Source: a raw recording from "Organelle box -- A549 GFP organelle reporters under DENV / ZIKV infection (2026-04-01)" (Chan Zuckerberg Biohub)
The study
Live A549 human lung adenocarcinoma cells, each well carrying one GFP-tagged organelle marker (SEC61B, TOMM20, EEA1 or CLTA), were imaged in 3D every 6 hours on a spinning-disk confocal, uninfected or after dengue or Zika virus was added, with two replicate wells of each. The collection surveys organelles and cell shape over time; nobody chose this field for what it shows.

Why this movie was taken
It is one of 16 TOMM20 fields from the Zika wells (this one well B6). Left: GFP-TOMM20, marking the mitochondrial outer membrane, in grey, as a maximum projection that may not span the whole cell depth (gamma 0.7, fixed contrast, bright parts can saturate). Right: label-free phase of the same field, one plane. Scale 0.352 µm per pixel. Four frames, at 0, 6, 12 and 18 h after the first; filming began a few hours after virus was added, exact delay and dose not given. No channel reports which cells are infected. Cells can move, divide or detach unseen between frames; bleaching, drift and focus are uncorrected. Fields of one well may overlap and are not independent replicates.

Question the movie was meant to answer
Do mitochondrial distribution and form, cell shape or cell number change over 18 h in a Zika-exposed well, and if so, when and in which cells?

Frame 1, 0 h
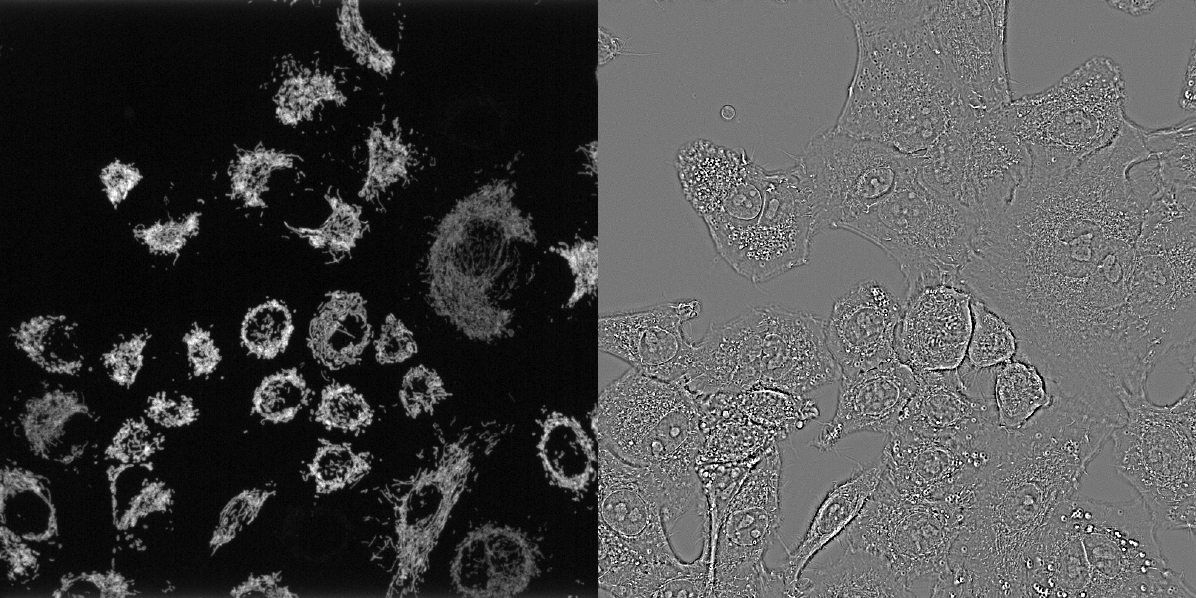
These A549 lung epithelial cells carry GFP-TOMM20, a receptor of the import complex in the mitochondrial outer membrane, so the signal outlines mitochondria but does not report their membrane potential or respiration. Mitochondria continually fuse, divide and travel, mostly along microtubules, which sets both their shape and their reach. Zika copies its RNA on remodelled ER membranes that contact mitochondria. In other work flavivirus infection has been linked to elongation in some cells and fragmentation in others, and Zika can cause ER-derived vacuoles and death. The movie asks whether any such change appears here.

The cells form a patchy, mostly attached sheet. Their mitochondria gather around the nucleus, leaving much of the thin outer cytoplasm sparsely occupied. Compact central cells hold them in perinuclear rings of short rods and tubules; several spread cells have one-sided crescents with longer tubules reaching outward. A very large, flat cell with apparently two nuclei has a dimmer, finer network, probably reflecting lower GFP-TOMM20 expression or wider spreading.

One cell, or close pair, at the sheet's free edge is packed with granules or vacuoles, its mitochondria in two clumps beside the nuclear region. That could be infection or ordinary stress. Since virus was added hours earlier, this is not an uninfected baseline.

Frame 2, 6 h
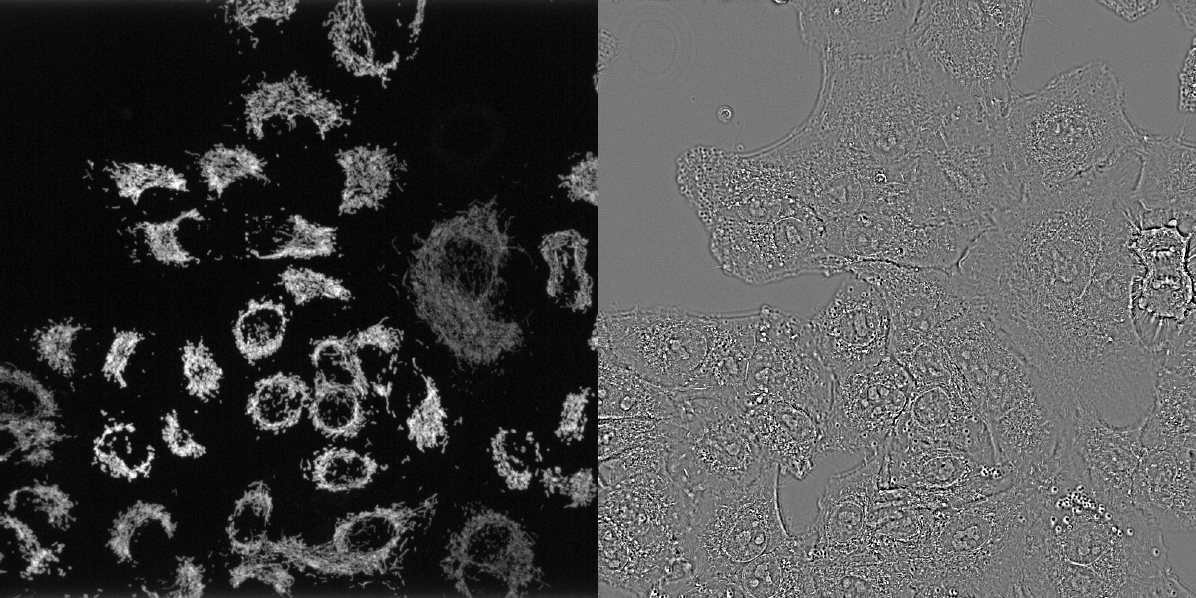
The cells keep spreading and dividing, with no field-wide mitochondrial collapse. At the right edge, a rounded cell held by retraction fibres is in late division: it is pinched at the middle, with a dense bar in each half that is probably a separating chromosome set. Its mitochondria line the periphery of both halves, so each daughter should inherit a share.

The rounded, sharply outlined central cells have flattened into the sheet, and open gaps have shrunk from about 19% to 15% of the field. Some may have been recently divided daughters re-spreading, though six hours is too long to trace each one. Four neighbouring central cells keep their closed perinuclear rings, so spreading has not reorganised mitochondria everywhere. Chunkier, shorter mitochondria stand out in two cells at lower left and in cells at lower right. The lower-left two sit where two compact, coarsely granular cells were stacked at 0 h with already short, partly branched mitochondria, so this state may have begun before filming.

The granular free-edge pair is flatter and less coarsely granular, with two nuclei visible and its mitochondrial clumps now broader. This favours two viable cells under passing stress over progressive viral damage, although focus affects granularity and infection remains possible. An uninfected well of this study also has coarsely granular cells at free edges, so granules alone do not mark infection.

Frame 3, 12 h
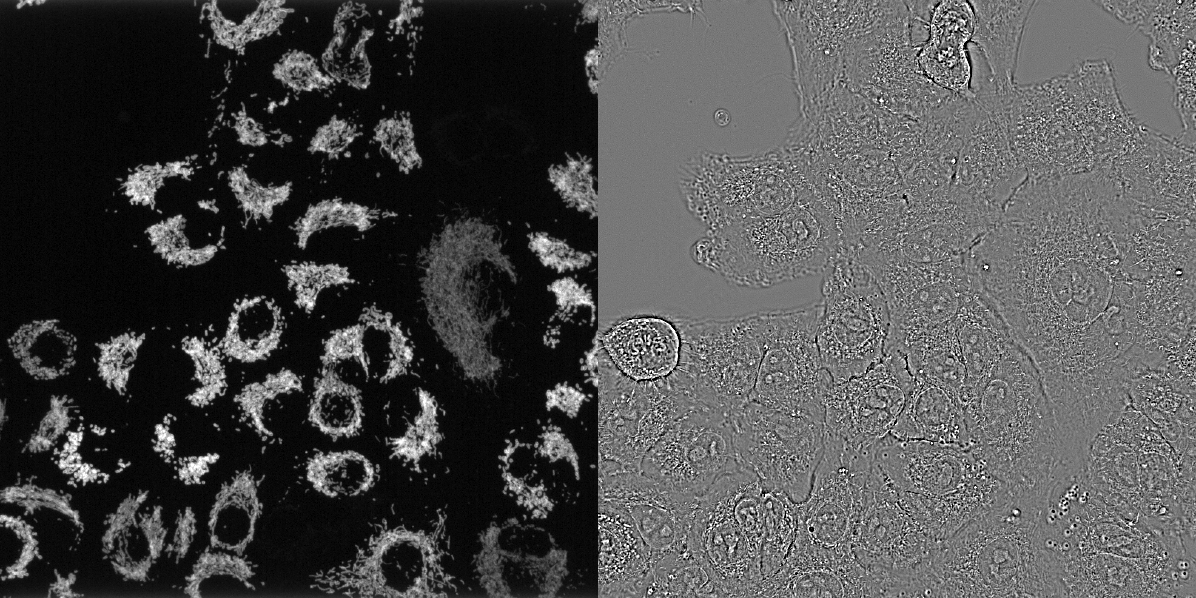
Mitochondrial fragmentation is now most obvious in two neighbouring cells at lower left, probably the same two that held short, chunky mitochondria at 6 h. Few tubules remain and the pieces crowd into broken, lumpy arcs around the nucleus. They are no wider (about 0.9 to 1 µm, near the limit of what this image resolves) and hardly brighter than at 6 h, so fission outpacing fusion, with clustering, fits better than new swelling. Both cells stay flat and attached, so this is not yet death. Zika fragments mitochondria in some cell types (PMC7381349, PMC10539660), but an uninfected well also contains cells with short mitochondria in crescents at this time, though less clumped. Uneven stress or light damage therefore remain open. The change is selective: most neighbours keep tubular networks.

Elsewhere, one central perinuclear ring has opened into a crescent while its three neighbours stay closed. The giant cell's fine network lies mostly on one side of its nuclei, as it already did at 0 h, so no lasting shift is shown.

Proliferation continues. A top cell is pinched in late division with mitochondria in both halves, and a left-edge cell has rounded up, probably in mitosis. Where the earlier dividing cell stood, two mitochondrial clusters in flattened cytoplasm probably mark its daughters re-spreading.

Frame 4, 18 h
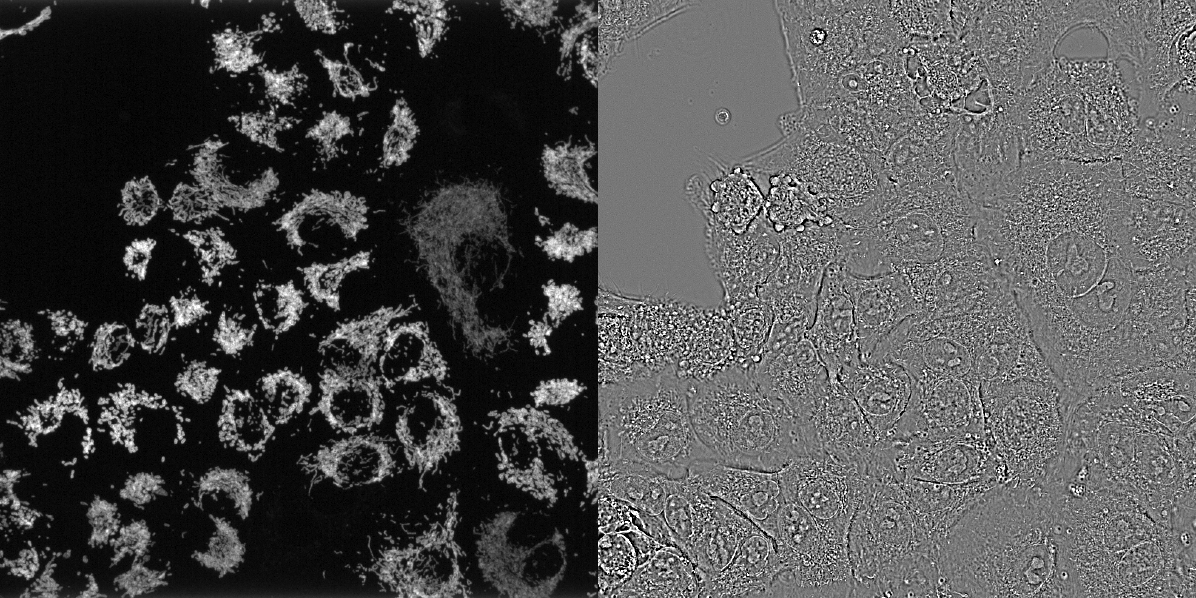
The two fragmented lower-left cells, if traced correctly, have stayed alive: their mitochondria remain short and bead-like but have loosened from clumps into a scattered arc around intact-looking nuclei in flat cytoplasm. Fission still seems to dominate, but clustering has eased, which argues against steady progression to death by 18 h.

At the free edge, where the upper cell of the granular pair lay, two adjoining cells are rounded and blebbing. Their well-formed tubular mitochondria and mirrored, touching arrangement favour daughters finishing division over apoptosis, which usually fragments mitochondria, though early death remains possible. If so, that once-granular cell was healthy enough to divide.

The rounded left-edge cell is gone. Several small cells now share a coarsely granular strip along that edge, two of them with fine tubules; some may be its daughters, but which neighbour divided cannot be resolved. The granules could reflect cells re-spreading, stress or vacuolation, with infection possible.

Several central cells carry longer tubules and the giant cell keeps its network, so mitochondria show no uniform response. Open space has fallen from about 12% to 9% of the field, and smaller, closer-packed cells suggest net growth. An uninfected field of this study also becomes crowded and contains short mitochondria at this time, so without an infection marker the differences cannot be assigned to Zika.

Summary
A549 cells continually remodel their mitochondria by fusion, fission and transport, and GFP-TOMM20 shows the resulting shape and reach, not membrane potential or respiration. At 0 h the cells form a patchy sheet, with mitochondria in perinuclear rings, crescents or outward networks. By 6 h rounded central cells have flattened, most central rings persist, and a dividing cell at the right edge carries mitochondria in both halves. At 12 h another cell divides at the top and one has rounded at the left edge, probably in mitosis. Two lower-left neighbours, already chunky at 6 h, now hold clumped, short mitochondria. By 18 h these cells, if traced correctly, are still attached and their short mitochondria are more scattered, while several central cells show longer tubules. Two free-edge cells are blebbing, more likely finishing division than dying, and a strip at the left edge has become coarsely granular. The sheet is denser: open space has halved, so growth has probably outweighed any loss.

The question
The movie answers partly. Mitochondrial form changes in a minority of cells: short, chunky forms stand out at lower left and lower right by 6 h, clump in the lower-left pair at 12 h and persist as beads at 18 h. Across the field, typical mitochondrial segment length stays near 1.1 µm throughout, a coarse measure that could miss small shifts. One central ring opens into a crescent at 12 h while its neighbours stay closed to that point. By eye, mitochondrial clusters rise from roughly 30 to 50 or more and cell-free area falls from about 19% to 9%, although clusters are not exact cell counts and cells may enter the field. Blebbing is limited to the free-edge pair at 18 h; coarse granularity is strongest in edge cells but was already present in some at 0 h. An uninfected field of the study also crowds over 18 h and contains short mitochondria in crescents at 12 and 18 h, and a second uninfected field has granular edge cells at 0 h. Attribution to Zika is therefore not possible: infection is unmarked, the first frame is post-exposure, and one uninfected field with usable fluorescence is too few for a rate comparison.

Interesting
1. The clumped pair at 12 h probably traces back to two chunky cells at 6 h and two compact, touching, coarsely granular cells at 0 h. They may be sisters of a division before filming, or neighbours sharing a local stress. Another Zika well has similar clumped mitochondria at 12 h and disintegrating cells close by at 18 h, whereas this pair survives. Confidence is low; filming every 10 minutes, followed by staining for viral envelope protein, would test lineage, infection and fate.

2. The giant, apparently binucleate cell keeps a fine, dim network and does not visibly divide while its neighbours do. A second dim, binucleate cell sits at lower right, and another field has more, so large binucleate cells may dilute or express less reporter. They may be polyploid after failed cytokinesis, possibly arrested or senescent. Their state is uncertain; DNA content, EdU and senescence staining would help, and endogenous TOMM20 staining would show whether dimness reflects low reporter expression.

3. That lower-right binucleate cell is surrounded by coarse, refractile granules at 0 h; they gather beside its nuclei by 6 h, a cluster remains at 12 h beyond its mitochondria, and few are left nearby by 18 h. Lipid droplet consumption is one possibility: Zika triggers lipophagy in hepatoma cells (PMC9667116) but causes droplet accumulation in neural cells (PMC9992922). Vacuole clearance, release, debris or focus are others, and similar granules occur in an uninfected well at 0 h. Confidence is low; BODIPY and LysoTracker with infection staining would distinguish them.

